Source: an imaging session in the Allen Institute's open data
# Deep visual cortex with nothing at stake: running amplifies the picture, and a new picture checks the running

A mouse that had learned to lick for water whenever a picture changed was shown the task with the spout taken away. It had nothing to gain by watching. For about a third of the hour it ran hard, and for most of the rest it sat still, sometimes for minutes on end. The excitatory cells deep in its primary visual cortex (V1) treated the same pictures very differently in the two conditions.

While the mouse ran, twice as many cells answered each picture, and 40 cells told about as much about the screen as all 172 did at rest. While it sat, a slow rhythm came and went, and the cells reported the pictures less well when it was strong. Vision also acted back on the legs. Within a fifth of a second of a picture change the running mouse braked, though only for certain pictures, and harder braking went with a larger response in V1.

## The cells and the experiment

The 172 neurons lay 375 µm below the surface of V1 in a male mouse aged 132 days, held by the head above a running disc. That depth is near the border of layers 4 and 5, and probably in upper layer 5. Layer 5 pyramidal cells combine input from the thalamus and the layers above, and send the result to other cortical areas, the striatum and the superior colliculus. The targets of these particular cells are unknown.

The cells expressed the calcium indicator GCaMP6f and were imaged 31 times a second. An "event" here is a sharp rise in a cell's fluorescence, after subtracting the glow of the surrounding axons and dendrites, called the neuropil. Imaging of this kind misses most isolated spikes (Huang et al., 2021, eLife), so events mainly mark bursts, and a silent cell may still be spiking. A cell counts as active on a flash if it has an event within about half a second. Such counts depend on how small a rise is accepted, so comparisons between conditions are firmer than absolute values.

Eight natural photographs were flashed for 250 ms every 750 ms. One repeated until another replaced it, which happened 356 times, and 201 flashes were omitted. The mouse had trained on a different set and had met these pictures in only two earlier sessions. Five minutes of grey screen came before and after, and ten repeats of a 30-second film ended the session. The mouse ran for 36% of the picture hour, typically at 33 cm/s, with a pupil 1.7 times its resting width. All measurements below come from this one session.

## Running doubles the response to pictures and adds little without them

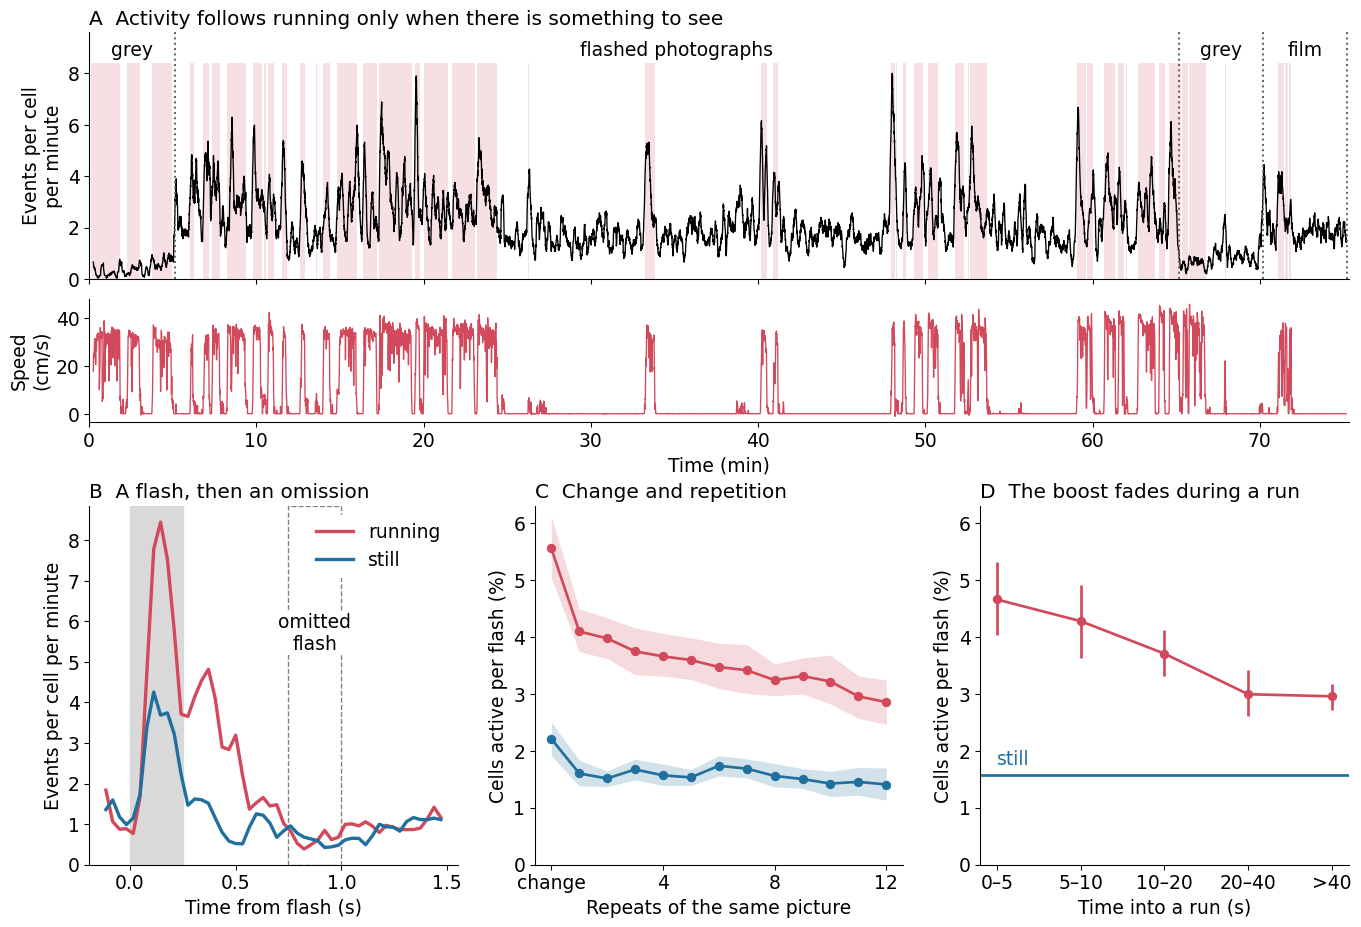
A flash activated 3.6% of the cells during running and 1.6% during stillness, a ratio of 2.2 (95% interval 2.0 to 2.5). Panel A shows activity rising with the runs, which are shaded pink. The gain held in each third of the hour, for all eight pictures, and at matched directions of gaze.

Without a picture the difference nearly vanished. On the first grey screen, cells produced 0.42 events per minute during running and 0.31 at rest; on the second, 0.76 and 0.85. One omitted flash was enough to bring the two states close together, at 0.9 and 0.8 events per minute, and the omission itself evoked no population burst (panel B). This also argues against shaking of the brain as the source of the extra events.

Running boosted the late part of the response most. In both states the cells began to respond about 80 ms after a picture appeared. The event rate was 1.5 times higher during running in the first 130 ms, about twice as high for the rest of the flash, and 3.1 times higher in the quarter second after the picture had gone. That late activity included a second peak, mostly from cells with no event during the flash, which may be a response to the picture's disappearance.

The cells did not all agree. Running significantly raised the responses of 85 and lowered those of 13, where chance would give about four of each. One cell fell from 15 events per minute at rest to 0.6 during running. A wide pupil, which signals arousal and also admits more light, accounted for only part of the gain. On the 120 flashes when the mouse was still with a wide pupil, 2.3% of cells were active, against 3.7% when it ran with a similar pupil.

Locomotor gain is well known in mouse V1 (Niell and Stryker, 2010), and excitatory cells in the upper layers likewise largely ignore running in darkness (Pakan et al., 2016, eLife). The usual explanation is that VIP interneurons silence the somatostatin interneurons that inhibit pyramidal cells, although that account fails in its simple form when a stimulus is present (Dipoppa et al., 2018, Neuron). Running also turns transient V1 responses into sustained ones (Horrocks et al., 2024, Nature Communications). The timing here would fit a weakening of whatever normally suppresses the cells after their first response, whether local inhibition or a pause in thalamic drive. Neither was recorded.

## Responses wane with repetition, and runs open with a surge

A changed picture activated 5.6% of cells during running, against 3.3% for a picture repeated four or more times. At rest the figures were 2.2% and 1.5% (panel C above). The advantage of a change was thus 1.7-fold in one state and 1.4-fold in the other, or 2.4-fold and 1.5-fold in the size of the fluorescence rise. Running therefore favoured changes more than uniform amplification would. A change and a repeat could be told apart from the population 86% of the time during running and 67% at rest, where guessing gives 50%.

The decline had two speeds. In both states the response dropped by about a quarter between the first and second showing. At rest it then levelled off, losing a statistically uncertain 8% between repeats 1–3 and repeats 8–12. During running it lost another 27% over the same stretch.

Less expected was that part of running's boost faded within a run (panel D). Repeated pictures activated 4.4% of cells in the first ten seconds of a run and 3.0% after twenty seconds, still about twice the resting level. Speed had not fallen (30 versus 33 cm/s), and the pupil was almost equally wide. However, nine in ten sustained runs began with a jump of the eyes, and gaze and eye jumps could account for a third to a half of the difference.

What faded was mainly scattered activity, some of which needed no flash. During omissions, cells produced 1.4 events per minute early in a run and 0.7 later. The most dependable cells, by contrast, answered their favourite picture just as often late in a run as early (74% and 72% of flashes), and the population identified the picture equally well. Running thus seems to bring both a lasting gain for well-driven cells and a brief, broad excitation.

The fast drop with repetition probably reflects adaptation in the pathways carrying the repeated picture, since a different picture restores the response. The slower drop could arise because amplified responses wear down synapses faster. The opening surge could come from a pulse of neuromodulator, helped by the eye jump moving the picture onto less adapted cells. These last two ideas are guesses.

## The mouse brakes for some pictures, and V1 activity tracks how hard

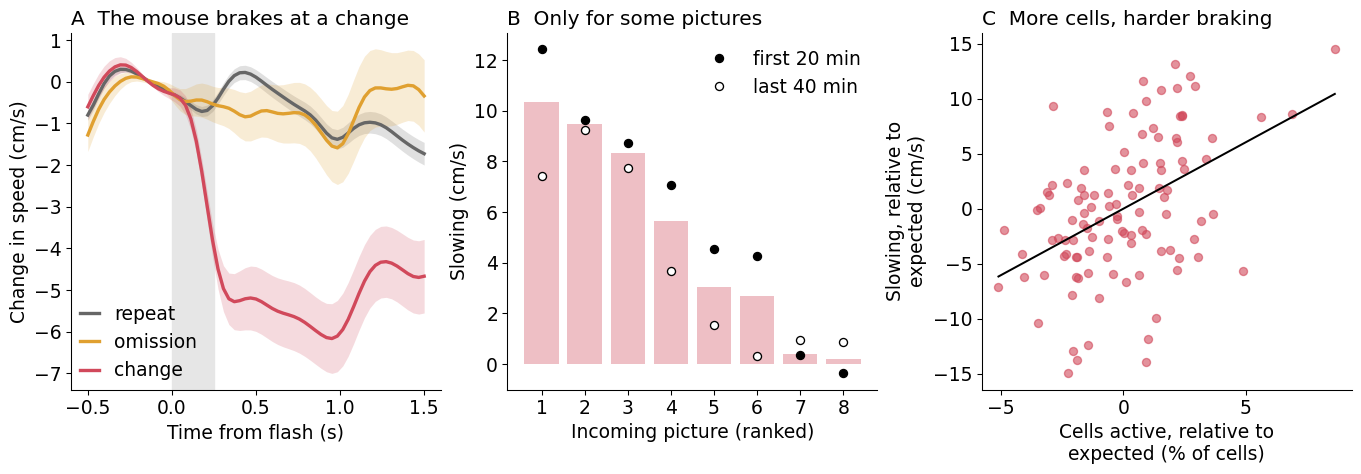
On the 110 changes that came during fast running, the mouse slowed by an average of 5.4 cm/s from 35 cm/s (95% interval 4.1 to 6.6). It slowed by 0.1 cm/s after repeats and 0.7 after omissions, neither distinguishable from zero. Cortex moved first. Its responses to changes and repeats separated at 80 to 110 ms, and running speed separated at about 170 ms.

Under the rule the mouse had learned, all changes were equal, but its legs discriminated. Three incoming pictures slowed it by 8 to 10 cm/s, and two by less than 0.5 (10 to 17 changes each; p = 0.002 for a difference among pictures). The pattern in the first twenty minutes recurred in the last forty, with a correlation of 0.86. The outgoing picture had a weaker influence of its own.

For a given picture, speed, pupil size and time in the session, changes that activated more cells came with harder braking (rank correlation 0.43, p < 0.001). Much of that activity arrived after braking had begun, but a weaker link of 0.24 was already present in the cells' first 200 ms of fluorescence. Slowing did not itself seem to excite the cells, because it bore no relation to their activity on repeated flashes.

A large V1 response was not sufficient, however. The 39 changes with essentially no braking still activated 5.1% of cells. The two pictures that failed to slow the mouse activated at least as many cells as two of the most effective ones. What marked the ineffective pair was that their first showing stood out least from their repeats, recruiting 1.3 to 1.4 times as many cells, against 1.5 to 2.6 times for the others. With only eight pictures, that is a hint.

Projections from V1 to the superior colliculus are known to drive a brief arrest of running after a sudden light (Liang et al., 2015, Neuron). The short delay of this braking would suit such a reflex. It could also be a remnant of the trained habit of slowing to lick, with some pictures easier to notice than others. A shared fluctuation in attention could produce the link to V1 without these cells causing anything.

## A few dependable cells carry the picture

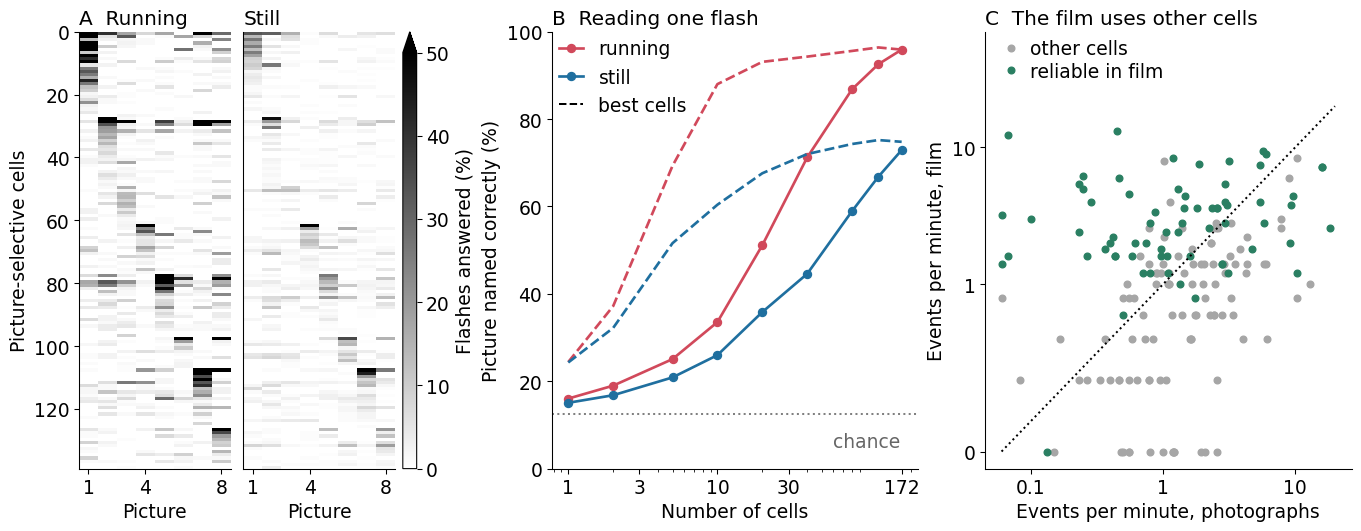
Most cells, 139 of 172, distinguished among the pictures, and the favourite typically drew 54% of a cell's response. Yet the typical selective cell answered its favourite on only 7 to 10% of flashes during running and 3% at rest. A small group stood apart. During running, 18 cells answered more than half the time, and six answered on 93 to 99% of flashes. At rest only two cells passed the halfway mark (panel A). Neighbouring cells were no more likely to share a favourite than distant ones.

The median cell produced 1.3 events per minute, and the busiest tenth of cells produced 42% of all events. Event sizes had a long tail, with the largest 1% exceeding six times the median. Running made events twice as frequent but only about 14% larger. An average flash activated six cells during running and three at rest. At rest, 12% of flashes activated none, compared with 0.6% during running.

This was enough to identify the picture. A linear readout of every cell's rise in fluorescence, tested on flashes it had not seen, was right 96% of the time during running and 73% at rest, against a chance level of 12.5% (panel B). Calcium lingering from earlier showings, if also used, lifted the resting score to about 90%. During running, 40 random cells reached 71%. Eight well-chosen cells, one per picture, reached 84%, and sixteen reached 93%. The neuropil also carried picture information, but the cells' discrete events alone gave 91% during running and 64% at rest. The same population revealed whether the mouse was running with 88% accuracy.

Running mostly strengthened an existing code. A readout built from resting responses scored 92% on running responses, better than in its own state. Adaptation cost little, since accuracy during running was still 94% after ten or more repeats. Nor did drift matter much during running. Eight of the 78 more active cells changed their responsiveness over fourfold during the hour, yet a readout from the first twenty minutes scored 93% in the last twenty.

A survey across visual areas also traced better decoding during running to more reliable single cells (Christensen and Pillow, 2022, Nature Communications). A plausible mechanism is a high threshold for bursting. Many cells would receive selective input that rarely crosses it, and extra drive during running would carry the best-matched few across almost every time.

## The film wakes some of the quiet cells

Many cells that did little for the photographs were not generally unresponsive (panel C above). The quietest third rose from an average of 0.45 events per minute during the photographs to 1.8 during the film, although the mouse mostly sat through it. The rise was uneven. About 40% of these cells clearly increased, and ten supplied two thirds of the group's film events. Of the 69 cells that followed the film reliably across repeats, 27 came from that quietest third and 24 from the busiest third. Cells that stayed silent all session would not have been detected at all.

A cell's activity during the photographs said little about its activity during the film. With the mouse at rest, the rank correlation was 0.28, compared with 0.75 between two separate five-minute stretches of photographs. The population identified which of the film's 30 seconds was playing 88% of the time, and 40 random cells managed 65%.

Which cells look dependable therefore depends largely on the stimulus. The likely reason is that each cell needs a particular combination of shape, position and motion, which eight static pictures seldom supply.

## At rest, pictures are harder to read during a slow rhythm

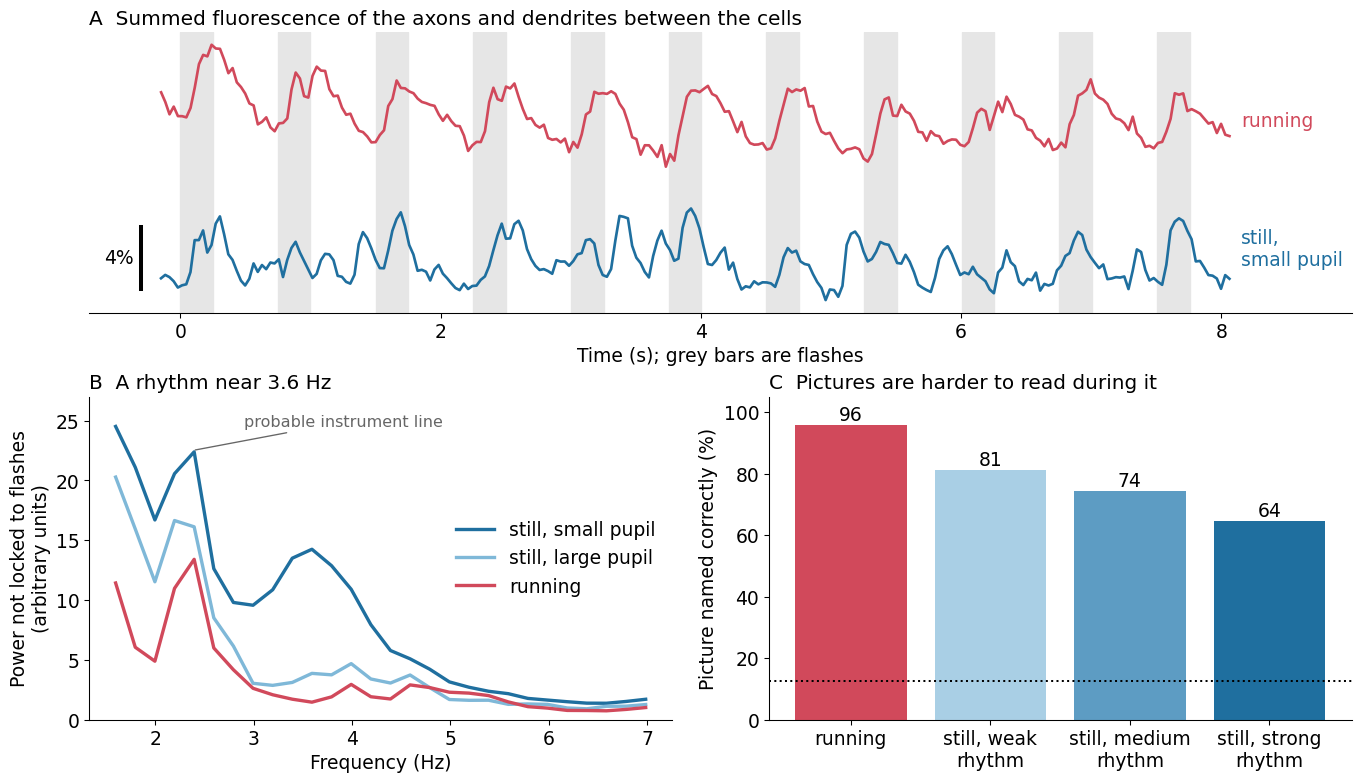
During running, the neuropil rose once per flash. When the mouse sat with a small pupil, it broke into extra waves, some of them between flashes (panel A shows a strong example). These formed a broad peak near 3.6 Hz (panel B). Power in that band was 5.5 times its level during running and three times its level in a still mouse with a wider pupil. A weaker peak appeared on the grey screen, so the flashes seem to promote the rhythm without being required for it. Brain motion showed no matching peak.

The cell bodies took part. When the rhythm was strong, events were about three times as frequent at its best phase as at its worst, much as they followed slower swings of the neuropil. Picture identification at rest fell from 81% to 74% to 64% across weak, medium and strong rhythm (panel C), and the dependable cells went from answering 30% of their favourite flashes to 16%. Both gaps survived allowance for picture, pupil and time, whereas pupil size alone barely predicted accuracy. The link was short-lived, since rhythm averaged over the second and a half before a flash predicted a loss of only about six percentage points. Even with little rhythm, the resting circuit fell well short of the running one.

In other work, visually evoked membrane potential oscillations at 3 to 5 Hz reduce the responsiveness of V1 neurons (Einstein et al., 2017, Journal of Neuroscience), and they have been tied to the loop between thalamus and cortex (Nestvogel and McCormick, 2022, Neuron). This is probably the same rhythm seen through calcium. If so, the resting cells may lose information partly because the loop, as well as the screen, decides when they can fire.

## On a grey screen, the picture groups leave little trace

With nothing to see, cells averaged 0.6 events per minute, a quarter of their rate during the photographs. About a third produced no event in nearly ten minutes, and five cells produced 30% of the total. Cells that were busy on grey were only slightly more likely to be busy during the photographs (rank correlation 0.31).

Among the 61 selective cells active enough to compare, pairs with similar picture preferences were barely more likely to be active together on grey (correlation below 0.1). Pairs whose responses fluctuated together from flash to flash showed a clearer, though still weak, tendency (0.14, p < 0.001). What spontaneous and evoked activity most clearly shared was their variability. That would follow if common inputs unrelated to picture preference, such as those signalling the animal's state, couple the cells in both conditions, although leftover neuropil glow could contribute. Ten minutes of such sparse activity gives estimates that are mostly noise, so a modest replay of the picture groups could have been missed.

## What carries beyond this mouse

Locomotor gain, sparse selectivity and the slow resting rhythm all agree with other studies. This session gives their sizes in one deep population, and shows that a single "passive" hour can contain both a nearly perfect picture code and a much less reliable one. The surge at the start of a run, the picture-specific braking and its link to V1 rest on one animal. With no active session or familiar pictures for comparison, none of them can yet be attributed to training, to the newness of the pictures, or to the absence of reward.

